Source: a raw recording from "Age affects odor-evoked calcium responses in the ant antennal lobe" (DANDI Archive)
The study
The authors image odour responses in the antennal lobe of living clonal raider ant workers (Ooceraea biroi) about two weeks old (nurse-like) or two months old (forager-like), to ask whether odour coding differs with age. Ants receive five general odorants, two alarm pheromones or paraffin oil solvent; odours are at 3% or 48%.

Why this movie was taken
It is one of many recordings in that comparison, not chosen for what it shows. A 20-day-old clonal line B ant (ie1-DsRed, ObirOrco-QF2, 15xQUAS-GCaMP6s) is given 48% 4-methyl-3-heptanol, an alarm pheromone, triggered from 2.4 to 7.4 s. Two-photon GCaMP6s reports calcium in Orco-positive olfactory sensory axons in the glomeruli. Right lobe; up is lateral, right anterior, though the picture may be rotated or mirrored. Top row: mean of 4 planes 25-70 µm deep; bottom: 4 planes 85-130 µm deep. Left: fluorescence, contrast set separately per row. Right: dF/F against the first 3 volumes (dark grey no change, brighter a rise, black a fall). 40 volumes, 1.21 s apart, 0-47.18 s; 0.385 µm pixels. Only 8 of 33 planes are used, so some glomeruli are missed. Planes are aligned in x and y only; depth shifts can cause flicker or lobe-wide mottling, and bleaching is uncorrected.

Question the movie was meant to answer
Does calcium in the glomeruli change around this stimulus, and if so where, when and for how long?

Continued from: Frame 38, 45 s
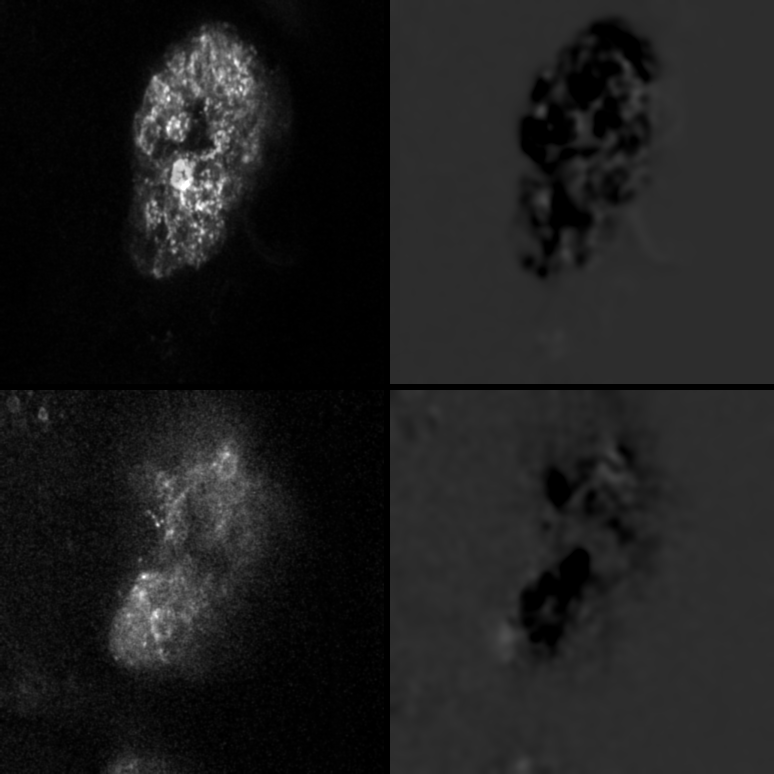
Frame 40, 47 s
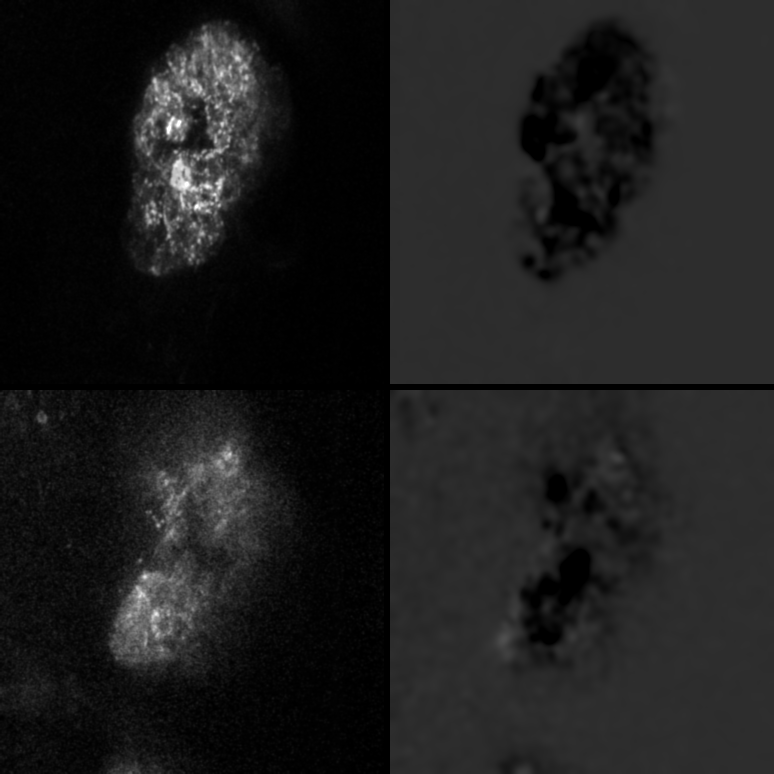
The brain has nearly come to rest, and the sensory terminals show no renewed alarm response. The lobe's outline barely moves, and the labelled structure beyond it leaves the shallow planes, as expected if tissue that had risen has sunk back. The two bright shallow glomeruli again sit beside the axon-poor core, which strengthens the identification of the second as the earlier partner.

The shallow terminals now match their starting pattern better than they did just before the jerk, yet stay about 20% dimmer. That points to bleaching more than depth for much of the lasting shallow loss; lasting inhibition is a poorer explanation. The deep planes return less exactly. The strong responder's likely ring is clear at 46 s, then blurs slightly; it has dimmed by about as much as the deep lobe around it, so no raised calcium is evident. The patch on the cluster's opposite edge persists, part slow response perhaps and part positional.

Overall, the movie supports a narrow response in two deep glomeruli, one bright and one dim, peaking around 10-12 s, and probably a slower third. All outlast the odour command by many seconds, but drift leaves their exact ends uncertain.

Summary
Odour receptors on the ant's antenna drive spikes in sensory axons, and calcium enters their terminals in receptor-specific glomeruli of the antennal lobe; GCaMP6s reports that entry. Before odour, the terminals show no distinct dF/F rise. During the alarm-pheromone command (2.4-7.4 s), a dim glomerulus at the deep cluster's edge responds by 6 s, and a brighter one inside the cluster by 7 s. The first peaks around 10 s, the second around 12 s. A patch on the cluster's opposite edge, probably a third responder, also starts at 7 s but peaks near 22 s. All outlast the command. The edge glomerulus is near baseline by 30 s and the bright one by about 35 s; the third stays raised. Meanwhile many shallow and neighbouring deep terminals darken gradually, probably from bleaching and depth drift. From 41 to 45 s the brain shifts and swings back, creating large false rises and falls. By 47 s it has nearly returned, with no renewed response.

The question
Yes for these planes, with uncertain ends. Calcium rises around the stimulus in two deep glomeruli and probably a third. The bright one is clear from 7 s, rises by roughly 70% at 12 s, keeps more than half of that to about 27 s and returns to baseline near 35 s without an abrupt step. The edge glomerulus runs from about 6 to 30 s and roughly doubles its low fluorescence. The third runs from 7 s and does not clearly end; drift probably adds to its late signal. All three rise again in a second pheromone trial of this ant, and none shows such a stimulus-timed rise in its solvent trial. That control was disturbed by a brain movement in its first volumes, which resembles the 42 s shift here and shows that such shifts need no pheromone. The far-end deep rise also appears late in solvent, so it is probably displacement. No shallow glomerulus clearly responds. Omitted planes could hide others, and these recordings do not test other odours.

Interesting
1. The responses outlast the command and normal GCaMP6s decay by many seconds, and do so again in the second trial. Lingering pheromone or persistent receptor firing could prolong an alarm signal; fly olfactory sensory axons can also show stimulus-outlasting calcium (PMC5960692). I am confident of a tail to about 27 s, less so of its later course. Measuring odour at the antenna with a photoionization detector while recording antennal spikes would separate these.

2. The three sites differ in timing: edge first, bright one next, third slowest. Receptors with different sensitivity or adaptation could turn one pheromone pulse into a sequence. Confidence is moderate for the third site, because it lies at the tissue margin and never fully recovers. Repeated trials at several doses, with depth correction, would test it.

3. The bright responder has a bright rim around a darker core at rest, during recovery and at 36 s when signal is low. Sensory axons probably end mainly at its rim, leaving the core to other neurites. Confidence is moderate, because depth changes the profile. High-resolution imaging with synaptic and projection-neuron labels would test it.

